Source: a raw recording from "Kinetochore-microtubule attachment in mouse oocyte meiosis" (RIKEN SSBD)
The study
The authors ask how kinetochore-microtubule attachments are regulated in space and time during meiosis I in mouse oocytes, including the roles of bivalent stretching, Aurora B/C kinase and kinetochore phosphorylation.

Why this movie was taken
It belongs to a set following kinetochores and chromosomes in live oocytes. The archive says AZD1152, an Aurora B/C inhibitor, was added 3 h after nuclear envelope breakdown. The frame of addition is not recorded, and the set may include untreated controls, so treatment here is uncertain despite "AZD" in the file name. Left: confocal fluorescence, maximum projection of 17 planes 1.5 µm apart; green is mEGFP-CENP-C (kinetochores), magenta is H2B-mCherry (chromosomes). Right: transmitted light, middle plane only. Field 30 µm, 0.119 µm per pixel. 43 frames, about 5.07 min apart, 0 to 212.7 min from the first frame, whose stage is not recorded. Projection hides depth; images are smoothed, gamma 0.8, with fixed contrast and uncorrected bleaching. Whole-field jumps are probably microscope re-centring. The recording was not selected for its content and may be uneventful.

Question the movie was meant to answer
How do the positions and arrangement of kinetochores and chromosomes change over time, if at all, in an oocyte from this inhibitor experiment?

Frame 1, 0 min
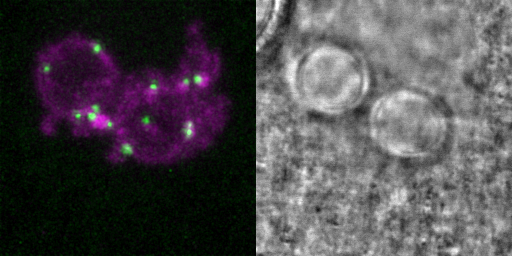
This is a mouse oocyte carrying 20 bivalents, each a pair of homologous chromosomes joined by crossovers. Each homologue's two sister kinetochores normally act together, so a bivalent has two kinetochore units that must attach to opposite spindle poles. In mouse oocytes the spindle assembles without centrioles after nuclear envelope breakdown, and many early attachments are wrong. Aurora B/C phosphorylates kinetochores and destabilises faulty attachments, and the study asks how this control changes as bivalents become stretched.

The oocyte appears to be still in prophase I, with its nucleus (germinal vesicle) intact. Transmitted light shows two round nucleoli, each about 8–9 µm across, beside smooth nucleoplasm that gives way to granular cytoplasm. H2B chromatin wraps both nucleoli as diffuse shells, resembling the "surrounded nucleolus" state of fully grown oocytes, and no separate bivalents are visible. CENP-C marks only about a dozen foci, far fewer than 40, so centromeres are probably clustered; projection overlap may add to this. Several foci border an H2B-dense patch between the nucleoli, probably pericentromeric heterochromatin.

Kinetochores are therefore probably not yet attached to microtubules. If the archived schedule applies, inhibitor has not been added, so what follows first should be untreated meiotic resumption.

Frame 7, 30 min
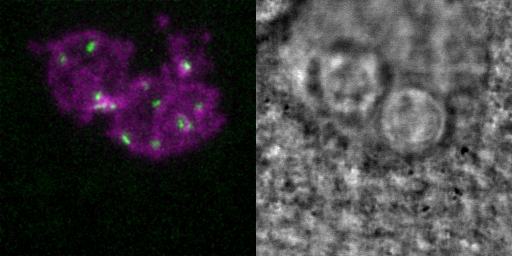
The oocyte is still before nuclear envelope breakdown, though probably close to it. Its nucleus still retains soluble protein: both markers stay higher in the chromatin-free nucleoplasm than in the cytoplasm at 30 min, as they were at the start. Smooth nucleoplasm remains distinct from granular cytoplasm, both nucleoli persist, and no separate bivalents have condensed. Through 25 min the H2B shells stay largely hollow and CENP-C foci keep roughly the same neighbours. One close pair of foci beside the second nucleolus appears separate, merges at 10 min and separates again by 15 min, as a slowly turning pair would in projection. The clustered centromeres are not dispersing.

The clearest change comes at 30 min. The first nucleolus becomes mottled and uneven at its edge, H2B signal fills both shells, and several CENP-C foci look elongated. This could be early nucleolar disassembly and chromatin reorganisation, probably driven by rising CDK1 activity as meiosis resumes. However, a depth shift could bring the shell caps into the projection and change the nucleolar cross-section, and movement during the stack could smear the foci, so one frame cannot settle it. The second nucleolus already had an outline of roughly 7.5–8 µm at 10–20 min, so its size adds little. Nothing suggests microtubule-driven kinetochore movement yet.

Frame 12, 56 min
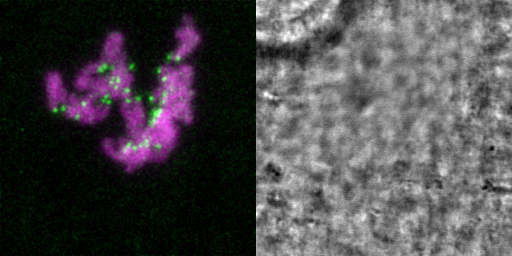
The oocyte has resumed meiosis: its nuclear envelope probably breaks down between 30 and 35 min and its nucleoli disassemble. Unbound CENP-C and H2B, which had been richer in the nucleoplasm than in the cytoplasm, fall sharply there by 35 min while H2B rises slightly in the cytoplasm, as expected if the envelope no longer holds them in. The nucleoli fade in the same frame and are gone by 41 min, supporting the earlier suspicion of disassembly at 30 min, and the smooth nucleoplasm loses its sharp border. The envelope itself is unlabelled.

The H2B shells collapse into bright, thick arms by 41–46 min, consistent with CDK1- and condensin-driven compaction. Centromere clusters persist until then, but between 46 and 56 min CENP-C resolves into at least 30 small foci, so kinetochores separate after most of the compaction. By 56 min many line the inner side of the curved chromosome mass, with arms pointing outward. In other mouse oocytes, early microtubules organise such an arrangement, so they are probably acting here, though unlabelled.

Dating breakdown to about 30–35 min puts inhibitor addition near 210–215 min, so nearly all of this recording should precede it.

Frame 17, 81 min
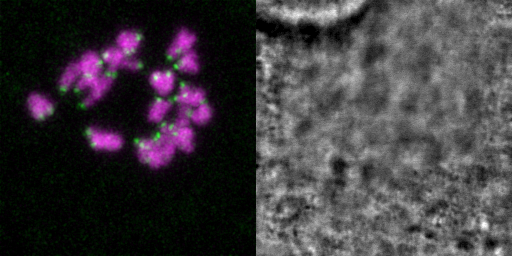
The oocyte is in early prometaphase, about 46–51 min after probable breakdown: it resolves its chromosome mass into bivalents and spreads them around a central space. The mass loosens from 66 min, and the last bright CENP-C cluster separates into single foci by about 71 min. At 76–81 min bivalents form an incomplete ring around a chromatin-free centre some 6–7 µm across. Because the projection spans many planes, that emptiness argues against chromosomes simply covering a ball. It fits the prometaphase belt known from other mouse oocytes, where chromosomes move along a still spherical spindle to the rim of its future equator (PMC12457643), seen here partly end-on. The microtubules are unlabelled.

The clearest isolated bivalents carry two CENP-C foci about 1–1.7 µm apart at the same end, too far apart for typical sister pairs, so they are probably the two homologues' kinetochores lying side by side. These bivalents are not visibly stretched between opposite poles. Many kinetochores face inward, but one freed bivalent points its pair away from the main group, so orientation remains irregular.

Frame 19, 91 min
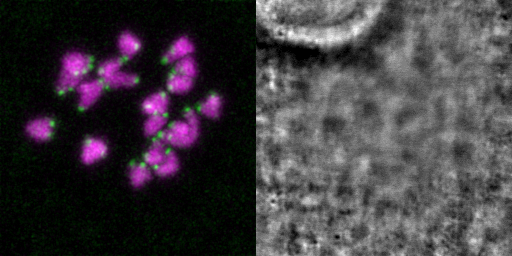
The oocyte remains in prometaphase, about 56–61 min after probable breakdown, and continues to separate and reorient bivalents without yet bi-orienting most of them. The mass on one side of the ring splits by 86 min, and one bivalent moves outward; most of this opening persists at 91 min. The chromosome group spreads only slightly, so this is mainly local rearrangement.

The two freed bivalents turn. One swings its CENP-C pair to face the main group, while the other changes from an elongated to a rounded profile with foci over its chromatin, probably tipping toward the optical axis. Unlabelled microtubules probably supply these forces, through kinetochores, arms or both.

On the crowded side, many kinetochores now border a narrow strip between neighbouring bivalents rather than the empty centre, so the belt is less regular than a simple inward-facing ring. A few tapered bivalents carry CENP-C at their tips, possibly reflecting early pulling, but overlap prevents pairing those foci confidently enough to call stretching.

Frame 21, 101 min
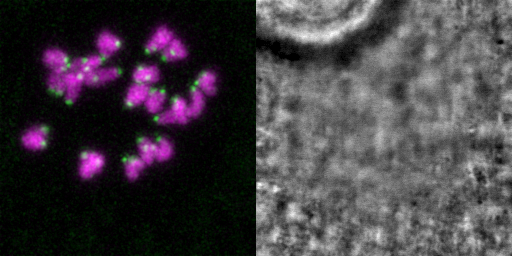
The oocyte remains in prometaphase, about 66–71 min after probable breakdown, and keeps regrouping bivalents without collecting them into a metaphase plate. On the crowded side, one bivalent leaves an outer stack of three by 96 min and joins a more inward group. By 101 min a lower group of three has separated, and CENP-C foci that faced each other across the strip move from about 1.4 to 3 µm apart. The strip was therefore a passing arrangement. The overall spread hardly grows, suggesting changing local pushes and pulls, probably from unlabelled microtubules.

A long bivalent on the opposite side provides a better stretching candidate: it keeps foci near both ends, about 3–3.5 µm apart, through all three time points. A tapered, curved profile on the crowded side may be another, but could be overlapping bivalents. The outermost freed bivalent still turns its side-by-side kinetochores toward the group, so tension, where present, is uneven among bivalents.

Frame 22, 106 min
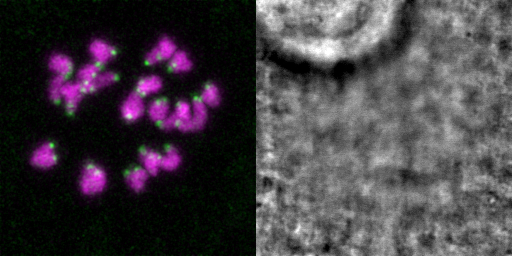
The oocyte remains in prometaphase, about 71–76 min after probable breakdown, and rearranges individual bivalents within the belt without gathering them into a plate. Most chromosomes shift together, probably stage or whole-cell drift, so only relative movements are informative. On the crowded side, one bivalent separates from its neighbour and a gap of dark cytoplasm opens between them. It is elongated, with a CENP-C focus at its free end and others about 3 µm away where it meets the next bivalent, so it may be stretched, although that second kinetochore could belong to the neighbour.

The long bivalent opposite still holds foci near both ends, about 3 µm apart, supporting sustained tension. By contrast, the lower bivalents mostly keep CENP-C at their inner ends, and the rounded freed one brings its two foci together there, from about 1.9 to 1.1 µm apart in projection. Its homologues are therefore probably not pulled apart, though tilt could shorten the gap. Bi-orientation is likely progressing bivalent by bivalent.

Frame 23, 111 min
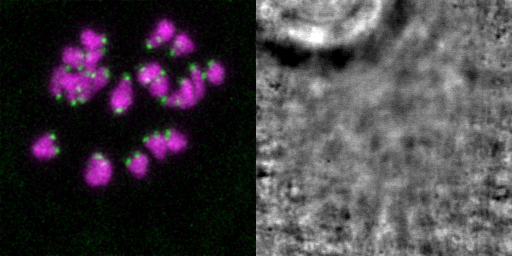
The oocyte remains in prometaphase, about 76–81 min after probable breakdown, and now shows its clearest stretched bivalent. The elongated bivalent on the crowded side pulls free of the neighbour that obscured its inner end. It stands alone with CENP-C at both tips, and the inner end tapers to its focus. This resolves the doubt at 106 min about which chromosome owned that second kinetochore. The foci are now about 4 µm apart in projection, up from roughly 3 µm, though less tilt could also lengthen the gap. Opposed pulling by unlabelled microtubules is the likely cause, so this bivalent is probably bi-oriented or becoming so.

Its former neighbour now packs against another rounded bivalent. On the opposite side, bivalents crowd together, and the long stretching candidate there can no longer be traced confidently. The lower bivalents still hold their kinetochores side by side, facing the group, so tension remains uneven and no plate has formed.

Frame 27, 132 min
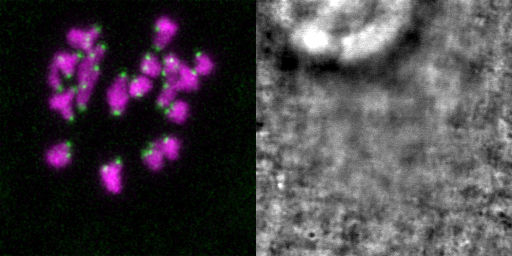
The oocyte, now about 96–101 min past probable envelope breakdown, begins aligning bivalents along a shared axis and gathering more of them into a loose band. The stretched bivalent holds CENP-C at both tips throughout, its foci widening modestly from about 4.1 to 4.5 µm, so tension is sustained. The group opposite its original neighbours, which had crowded together by 111 min and is now the crowded side, opens from 127 min into elongated profiles nearly parallel to it, with foci along their edges and tips. The longest is probably overlapping bivalents. This common direction suggests that the unlabelled spindle is becoming bipolar, so the ring is less likely to be an end-on belt, as I proposed at 81 min.

Two outlying bivalents join the group on the other side: one leaves its partner farther out, while another leaves the lower trio between 122 and 132 min. This looks like early congression. The four remaining lower bivalents keep paired kinetochores facing the empty centre, so bi-orientation remains incomplete and no compact plate exists.

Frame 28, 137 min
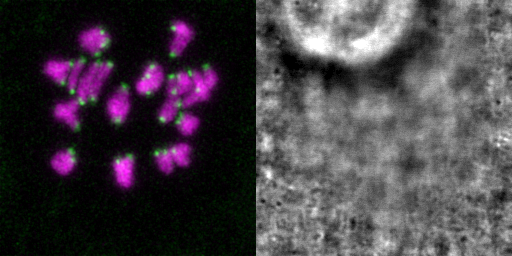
The oocyte, about 101–106 min past probable envelope breakdown, brings more bivalents onto the common axis and into register. The long profile suspected to be overlapping bivalents now resolves into two parallel ones, each apparently with CENP-C at both ends. Their ends, staggered at 132 min, now nearly line up, as though the two slid past each other. With foci about 4.5–5 µm apart, both are probably stretched and bi-oriented, and a slimmer neighbour looks similar. The first stretched bivalent shortens slightly, to about 4.2 µm, within what tilt or fluctuating tension could produce.

Congression is uneven. One lower bivalent moves about 1.5 µm closer to the stretched bivalent, kinetochores leading, while the others there largely keep their spacing. All four still hold their kinetochores side by side, facing the empty centre. If an unlabelled spindle pole lies in that gap, they may be attached mainly to it, their arms pushed outward. Inhibitor is still not expected on the archived schedule.

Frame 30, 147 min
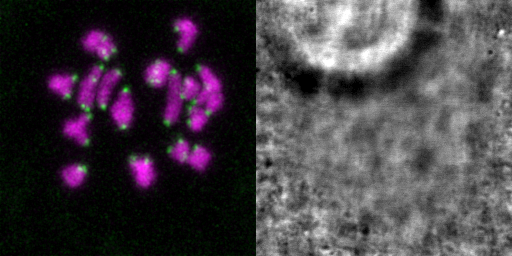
The oocyte, about 111–117 min past probable envelope breakdown, keeps its bi-oriented bivalents under tension and now shows a clear one opposite the crowded side. As neighbours there move aside, an evenly narrow bivalent emerges with CENP-C at both tips, about 6 µm apart. Its likely end foci were already about 5.2 µm apart at 137 min, so much of this is uncovering rather than new stretching. Its axis roughly matches those on the crowded side, supporting a shared bipolar spindle.

The first stretched bivalent stays near 4.5 µm. The slim neighbour now overlaps one parallel bivalent: their combined profile carries four foci, matching both earlier spacings.

Between 142 and 147 min, several outer bivalents shift around the group, while elongated ones nearly keep their axes, so this is not simple spindle rotation. One lower bivalent comes about 1 µm nearer the band, but the lower group's kinetochores still sit side by side facing inward, so congression remains incomplete.

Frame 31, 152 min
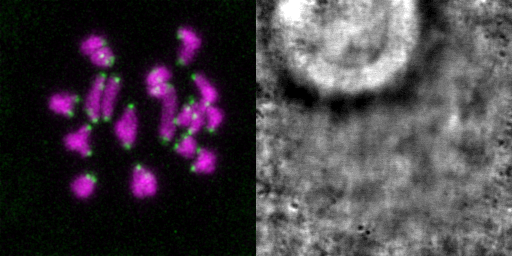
The oocyte, about 117–122 min past probable envelope breakdown, draws two more lower bivalents toward the band. The pair nearest the clear bivalent opposite the crowded side lags behind the shared drift of most chromosomes. As a result, its leading member gains roughly 2.5 µm on that bivalent's lower tip and comes almost level with it. Simple rotation would not explain this, because the two other lower bivalents and the farthest upper one drift together. Unlabelled microtubules are probably driving this congression, through kinetochores or arms.

Tension persists: foci stay about 4.7 µm apart on the first stretched bivalent and roughly 5–5.3 µm on the parallel two, which now lie closer side by side. The clear bivalent opposite remains about 6 µm long, although a rounded bivalent now overlaps its upper end. Its outer neighbours repack, and their joined chromatin splits into elongated and rounded parts.

The other two lower bivalents remain unstretched; one tilts its kinetochore pair so that one focus leads. No compact plate exists.

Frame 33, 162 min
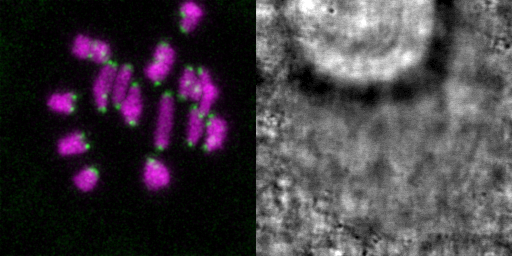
The oocyte, about 127–132 min past probable envelope breakdown, brings more bivalents under bipolar tension beyond the clear stretched bivalent. There, one bivalent with a bulging middle extends its end CENP-C foci from roughly 3.6 to 5.2 µm and turns closer to the common axis. A second emerges from overlap with foci about 4.4 µm apart; it may be the leading lower bivalent, but crowding prevents certain tracing. The trailing one also rises alongside them, supporting the congression seen at 152 min.

The clear bivalent, now uncovered at both tips, stays about 6.3–6.7 µm long. It slides more than 3 µm along the axis relative to the first stretched bivalent, so bi-orientation has not fixed these chromosomes at one equator.

Progress is not uniform: the farthest upper bivalent recedes roughly 3 µm from the group, and one outlier beside the crowded side narrows its inward-facing foci from about 3 to 1.4 µm, through relaxation or tilt. The two remaining lower bivalents stay unstretched, and no compact plate exists.

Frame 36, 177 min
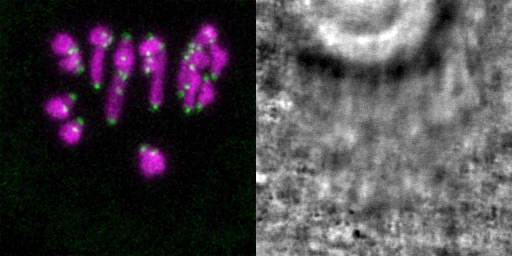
The oocyte, about 142–147 min past probable envelope breakdown, draws straggling bivalents inward and brings several stretched ones closer into register, probably through kinetochore and arm forces from an unlabelled bipolar spindle.

The clear stretched bivalent keeps foci about 6.4–6.7 µm apart through 172 min, then slides roughly 2.5 µm back toward the elongated crowded-side bivalents by 177 min. This largely reverses its earlier excursion, suggesting that opposing forces move a bi-oriented bivalent along the axis before it settles. Its upper end then overlaps a rounded neighbour, so its final length is uncertain.

Two lower bivalents gain about 1.6–2.7 µm on the elongated group, mostly after 172 min, and a side outlier packs against the outer stack. Their kinetochores still lie close together, so movement precedes visible stretching. The lone lower bivalent lags instead. The farthest upper bivalent stands apart at 172 min but not at 177 min. It has probably joined the outer group, which now ends in a bright rounded chromosome and carries about two more CENP-C foci, while total H2B signal does not fall as it would had a bivalent left the field. No compact plate exists.

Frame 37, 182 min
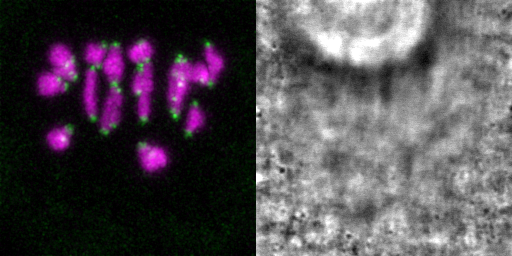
The oocyte, about 147–152 min past probable envelope breakdown, draws more bivalents into the loose band and separates some that had overlapped, as expected while an unlabelled bipolar spindle sorts them. The upper of the two side-lying lower bivalents closes about 3 µm on the nearby outer pair, while its companion mainly follows the shared drift. Both keep their two foci only 1.2–1.4 µm apart, so movement again precedes stretching. The lone lower bivalent no longer lags: the gap to the stretched bivalents above it narrows by nearly 2 µm.

A slender bivalent slides roughly 2.5 µm along the axis from behind a rounded neighbour, revealing CENP-C at both tips, about 5.9 µm apart. Beside it, a long profile resolves into two bivalents end to end, with foci about 4.7 and 5 µm apart. In the outer group opposite, a small one with foci at both ends moves about 2.5 µm the same way, leaving its neighbours. Bi-oriented bivalents therefore still shift along the spindle, and no compact plate exists.

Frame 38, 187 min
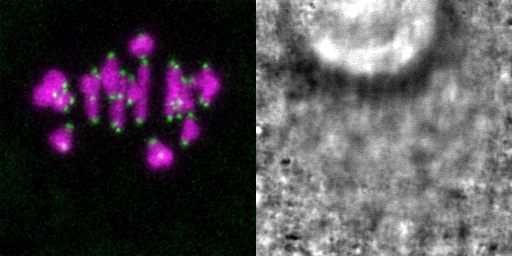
The oocyte, about 152–157 min past probable envelope breakdown, brings more bivalents into register, probably as opposed spindle forces shift bi-oriented ones along the axis. The lower tips of the central elongated bivalents barely move, so the shifts are not whole-group drift. A rounded bivalent above the slender one slides about 3.5 µm along it, and the farthest outer bivalent opposite moves roughly 2.5 µm the same way with foci steady at 4.6 µm. Two bivalents that lay end to end now overlap side by side. The outer stack also compacts toward the band's middle.

A short bivalent separates sideways with foci about 3 µm apart, uncovering a long neighbour of roughly 7 µm, so tension or geometry still differs widely between neighbours.

Alignment remains incomplete: a rounded bivalent recedes about 1 µm from the band, and the small outer one slips farther. Of the two lower bivalents, the central one stays unstretched with its kinetochores leading, while the side-lying one shows a faint second focus about 2.5 µm behind its leading kinetochores, so it may be starting to stretch or tilting into the image plane. The band is more orderly but not yet a compact plate.

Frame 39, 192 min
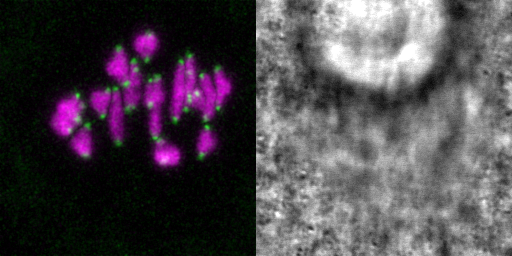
The oocyte, about 157–162 min past probable envelope breakdown, keeps sliding bi-oriented bivalents along the axis and appears to bring one lower straggler under bipolar tension. The side-lying lower bivalent now has CENP-C clearly at opposite ends, about 3.5 µm apart, up from roughly 2.5 µm at 187 min, though tilt may add to the gain.

One elongated profile resolves into a short bivalent, its foci about 3.2 µm apart, beside a slender one of about 6.4 µm. Opposite, the crowded profile separates into parallel bivalents.

Alignment does not improve everywhere. The roughly 7 µm bivalent pulls about 2 µm clear of the upper rounded one while keeping its length; its other tip meets the central lower bivalent's kinetochores. The outer stack shifts toward the side-lying bivalent, skewing the band. Opposed spindle forces are probably still unbalanced, and no compact plate exists.

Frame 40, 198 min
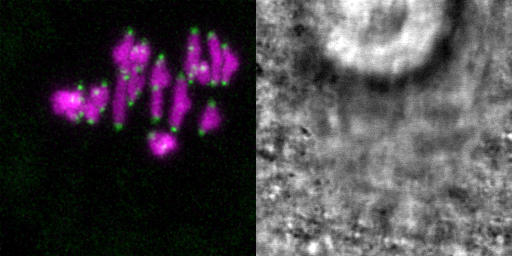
The oocyte, about 162–167 min past probable envelope breakdown, draws in a major straggler while bi-oriented bivalents still slide past one another. Most chromosomes drift together by roughly 2 µm, but the upper rounded bivalent moves against this, gaining about 3 µm on the band and overlapping the bivalents there.

Within the band, a long bivalent slides 3–4 µm clear of its former parallel neighbour while its foci stay about 6.5 µm apart. The outer bivalents beside it shift the other way, bringing several lower tips into register but staggering them against the centre. Opposing spindle forces probably remain unequal between bivalents.

The side-lying lower bivalent packs against a short neighbour, and foci probably belonging to it remain about 3.5 µm apart, supporting the bipolar tension inferred at 192 min. The central lower bivalent loses contact with the roughly 7 µm bivalent's tip as a gap of nearly 2 µm opens, and it remains rounded. No compact plate exists.

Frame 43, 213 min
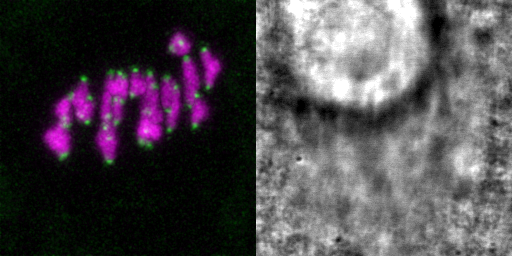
The oocyte, about 177–182 min past probable envelope breakdown, recovers two stragglers but still lets bivalents leave the band, so alignment remains dynamic. By 203 min, the small outer bivalent closes its gap of about 2 µm to the stack and stays joined, its foci at opposite ends. The central lower bivalent touches the long bivalent's tip by 203 min and packs against the elongated chromosomes by 213 min. Some CENP-C foci now face away from the band, possibly as it reorients, though overlap hides their ownership. The side-lying mass opens and its bivalents turn closer to the common axis.

The long bivalent keeps its displaced position through 203 min. The stagger closes only at 213 min, when part of the outer stack slides nearly 3 µm toward the centre's level and several upper tips line up. In the same frame, another profile projects 3–4 µm beyond its neighbours. A rounded bivalent with close foci also emerges beyond the outer stack, probably lacking balanced attachment.

The recording ends without a compact plate or homologue separation. On the archived schedule, inhibitor would come at about the last frame. Other mouse oocytes are scored as metaphase I at 4–6 h after breakdown (PMC7253481), so incomplete alignment at about 3 h fits normal timing and need not reflect Aurora inhibition.

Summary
This oocyte leaves prophase arrest, condenses its bivalents and begins aligning them on an unlabelled spindle. At 0 min chromatin surrounds two nucleoli and centromeres are clustered. Unbound CENP-C and H2B drop out of the nucleoplasm between 30 and 35 min, so the envelope probably breaks down then, and the nucleoli dissolve by 41 min. H2B chromatin then compacts, CENP-C clusters resolve into separate kinetochores by about 71 min, and bivalents spread around a chromatin-free centre.

Early on, many bivalents hold both homologues' kinetochores side by side. Microtubules from opposite poles normally pull these apart, stretching the bivalent. A clear case appears at 111 min, with foci about 4 µm apart. From 127 min more bivalents elongate along a common axis, some reaching 6–7 µm, which suggests a bipolar spindle. Stragglers are drawn in between 132 and 213 min, while stretched bivalents slide back and forth. The recording ends with a loose band, no compact plate and no homologue separation.

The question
The movie clearly shows how arrangement changes: clustered centromeres (0 min), scattered bivalents with many paired kinetochores (101 min), mixed stretched and unstretched bivalents (137 min), then a parallel band with many CENP-C foci at chromosome tips (182 and 213 min). Bi-orientation therefore appears to spread bivalent by bivalent over more than 100 min.

It only partly answers the question, because it says nothing secure about the inhibitor. Three hours after probable breakdown is about 210–215 min, at about the last frame, so this is probably a pre-treatment part, or a control. Two other oocytes of the set likewise start in prophase and end with stretched and unstretched bivalents mixed. At about 3 h an incomplete plate is not abnormal, since other mouse oocytes are scored as metaphase I at 4–6 h (PMC7253481). Attachments and Aurora activity are also unlabelled, so tension is inferred from bivalent shape alone.

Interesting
1. Stretched bivalents slide 2–4 µm along the axis at nearly constant length (152–198 min). Tension and alignment may be controlled separately, perhaps with sister kinetochores coordinating their pulling. I am fairly sure of the sliding, less of the cause. Three-dimensional tracking with labelled microtubules, at shorter intervals, would test it.

2. Lower stragglers keep kinetochores side by side and facing the group, and approach before visibly stretching (137–182 min). They may be attached mainly to one pole, or moved through their arms. I am moderately sure of the order, since tilt can hide stretching. Labelled poles, cold-stable microtubule imaging and chromokinesin depletion could separate these.

3. Centromere clusters outlast most chromatin compaction, separating mainly at 46–71 min. Heterochromatin links may need microtubule forces or continued condensation to release. I am fairly sure of the delay, though projection may merge neighbours; the cause is a guess. Adding nocodazole before breakdown, or depleting condensin, would test each.

